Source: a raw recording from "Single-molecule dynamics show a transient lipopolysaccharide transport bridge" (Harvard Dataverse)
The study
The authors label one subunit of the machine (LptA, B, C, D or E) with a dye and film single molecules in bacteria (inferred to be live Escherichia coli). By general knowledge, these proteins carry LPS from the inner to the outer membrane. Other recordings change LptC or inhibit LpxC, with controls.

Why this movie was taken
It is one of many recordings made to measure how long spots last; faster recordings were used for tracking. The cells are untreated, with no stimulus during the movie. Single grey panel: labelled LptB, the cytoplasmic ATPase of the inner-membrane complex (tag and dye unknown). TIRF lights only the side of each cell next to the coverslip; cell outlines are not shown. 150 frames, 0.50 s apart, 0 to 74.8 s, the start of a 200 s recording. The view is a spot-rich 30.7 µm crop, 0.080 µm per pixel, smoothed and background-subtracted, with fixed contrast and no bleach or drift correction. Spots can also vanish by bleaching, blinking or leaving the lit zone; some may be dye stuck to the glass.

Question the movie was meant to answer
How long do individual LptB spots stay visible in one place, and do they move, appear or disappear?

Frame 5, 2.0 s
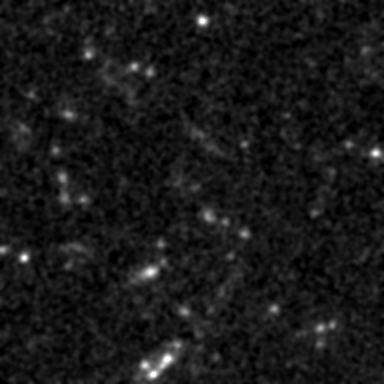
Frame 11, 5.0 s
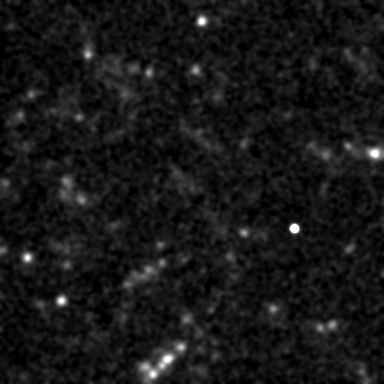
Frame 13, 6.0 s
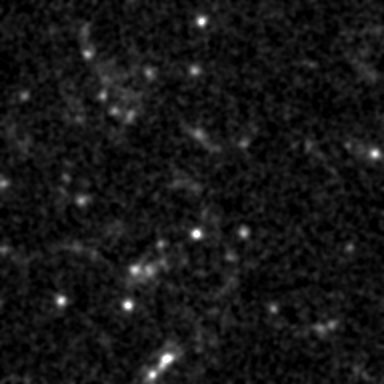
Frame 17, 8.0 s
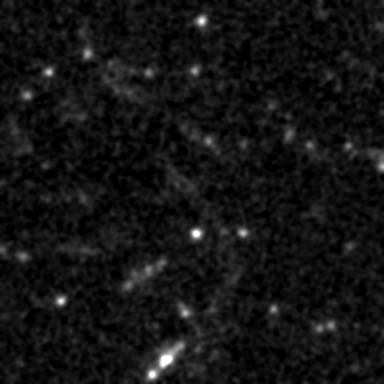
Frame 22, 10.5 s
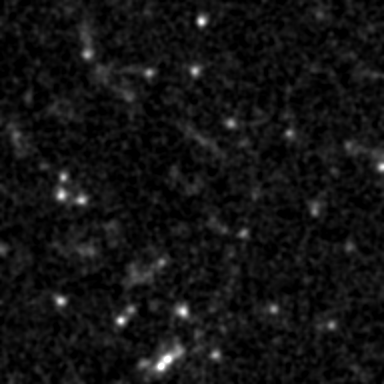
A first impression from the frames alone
The three-spot group forms on three places that already held weak LptB peaks at 2.0 s. Note 6 said the trio built up where there was only haze. The close-ups show three weaker peaks at 2.0 s with nearly the same triangular layout, each within roughly 0.1 to 0.2 µm of a later bright spot at 10.5 to 12.6 s. One corner also shows weak signal at 4.0, 5.0, 6.0 and 8.5 s and stays occupied to 16.6 s. Another still has a weak peak at 14.6 and 16.6 s, after its bright LptB has gone. Mobile LptB stopping at random in a patch about 2 µm across would not be expected to redraw the same triangle. Inference: the cell offers a few fixed docking places, perhaps LptD/E or LptA-bearing sites, that fill and empty. Alternatively, the same residents were present throughout but dim.

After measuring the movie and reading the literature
Only one of three spots clearly reuses its place
Three bright protein spots in one bacterium seemed to land on three earlier faint spots, but in the 17 frames before, one place was occupied 11 times, one twice and one never, so fixed docking places are not shown.

The results against my reading come first. LptB spots do return to dark places more than an even scatter in the cell footprint predicts: 33 returns against 11.0 in four movies, above chance in 3 of 4. My first version said otherwise because of a mismatched null. Random triangles also seldom fit as well as the reported one (p 0.003 or less), and 2 of 10 early frames match it while only 1 of 95 frame pairs in this cell match each other. The decisive test, LptB and LptD in two colours on unsmoothed frames, cannot be run here.

LptB belongs to the inner-membrane pump that passes LPS to a protein bridge. The reader proposed that one cell offers three fixed places, because three faint peaks at 2.0 s resembled the bright trio at 10.5-12.6 s.

The faint peaks are real. Two are within 0.2 um of later spots; the third is 0.32-0.33 um off, beyond the reader's own limit. Over all 17 frames before the trio, a peak lay within 200 nm of the right place in 11, the upper in 2, the lower-left in none. At 2.0 s the upper peak is 0.3 um short of the site half a second before, and a similar peak is 0.8 um past it half a second after; that this is one molecule is inferred. The lower-left bright spot landed beside a dim peak that outlasts it. Only the right place persists, dims, brightens, is lost in one frame and is weakly refilled 25 s later.

Elsewhere, 3 of 23 new trios had a matching earlier triangle, all in one LptC movie. So three redrawn sites are not supported.

Single-place return is a separate matter. Compared with places where brief LptB visits occur, returns exceed expectation for gaps under 12.5 s (15 vs 7.4) but not longer (9 vs 10.3). LptC shows no excess by that measure. Flicker or the same molecule coming back would do this; a short-lived site might too. The pattern is measured; the cause is untested.

Excerpting contributed: the stills skipped 1.5 and 2.5 s, the frames where the upper peak is elsewhere. Spots about 0.6 um wide in a smoothed, enlarged crop blend easily in a patch of about 2 um. Static background subtraction does not make time-varying peaks.

The nearest paper opened, PMC12498426, calls bridge contacts transient but tracks nothing in cells. The source paper could not be opened. Nothing is established as new.

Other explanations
1. Fixed docking places (LptD/E or LptA-bearing), about 15%. For: R refilled at frames 85-88; LptB returns above even and haze-weighted nulls. Against: L 0 of 17, U 2 of 17; no long-gap excess over brief-visit places. No label for the outer-membrane partner: untested.
2. Same three residents, dim throughout, about 10% for all three, plausible for R alone. For: R never reaches its later baseline in frames 14-18. Against: U falls to 10-25 between visits; no early peak at L.
3. Dye stuck to glass at R, about 7%; not excluded. It sits in the cell haze.
4. Drift, focus or processing artefact, about 3%: drift is about 0.7 px early and 1-2 px overall; most steady unsaturated spots do not dim in frames 14-18.

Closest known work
Nearest opened: PMC12498426 (passages), in-vitro LptB2FGC NMR; calls the jelly-roll contacts needed for the bridge transient and cites Tork et al.; no live-cell positions, so site reuse is not addressed.
PMC11458178 (passages opened): spin-resonance study of LptB2FGC, cites Tork; passages give no live-cell positions.
PMC12738788 (passages) and PMC13742822 (searched inside, no match): structural work.
PMC9972910 (not opened, abstract only): LptF suppressors and the bridge.
PMC10842706 (source, could not be opened): same data; whether it tests site reuse is unknown. Left as new: nothing established.

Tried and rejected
My first report said returns were no commoner than chance (36 vs 38.4). That was wrong: lit gaps were removed from the observed count but not from the null. With the rule applied to both, LptB is 33 vs 11.0 and LptC 18 vs 12.2 (p 0.04). The implant control of a check (15 to 41 and 3 to 26 for 40 implants) still shows the count responds.
Per-lobe triangle null (threshold 15): p 0 of 3000 draws, against my reading; the script then crashed at threshold 18, and the lobes are uneven (18 pixels for U). Early peaks within 160 nm of any site: 11 of 41 (9 R, 2 U, 0 L), p 0.03-0.12 by footprint threshold.
Dwell-versus-brief recurrence without a dark-gap rule: 0.64-0.75 at short gaps, 0.22-0.38 beyond 12.5 s; brief 0.11-0.28; includes broken tracks and still-lit spots.
LptC against brief-visit places: 18 vs about 19. Pairs share events, so p values are approximate.
Not possible here: two-colour LptB/LptD, unsmoothed raw frames, bleaching or blinking control.

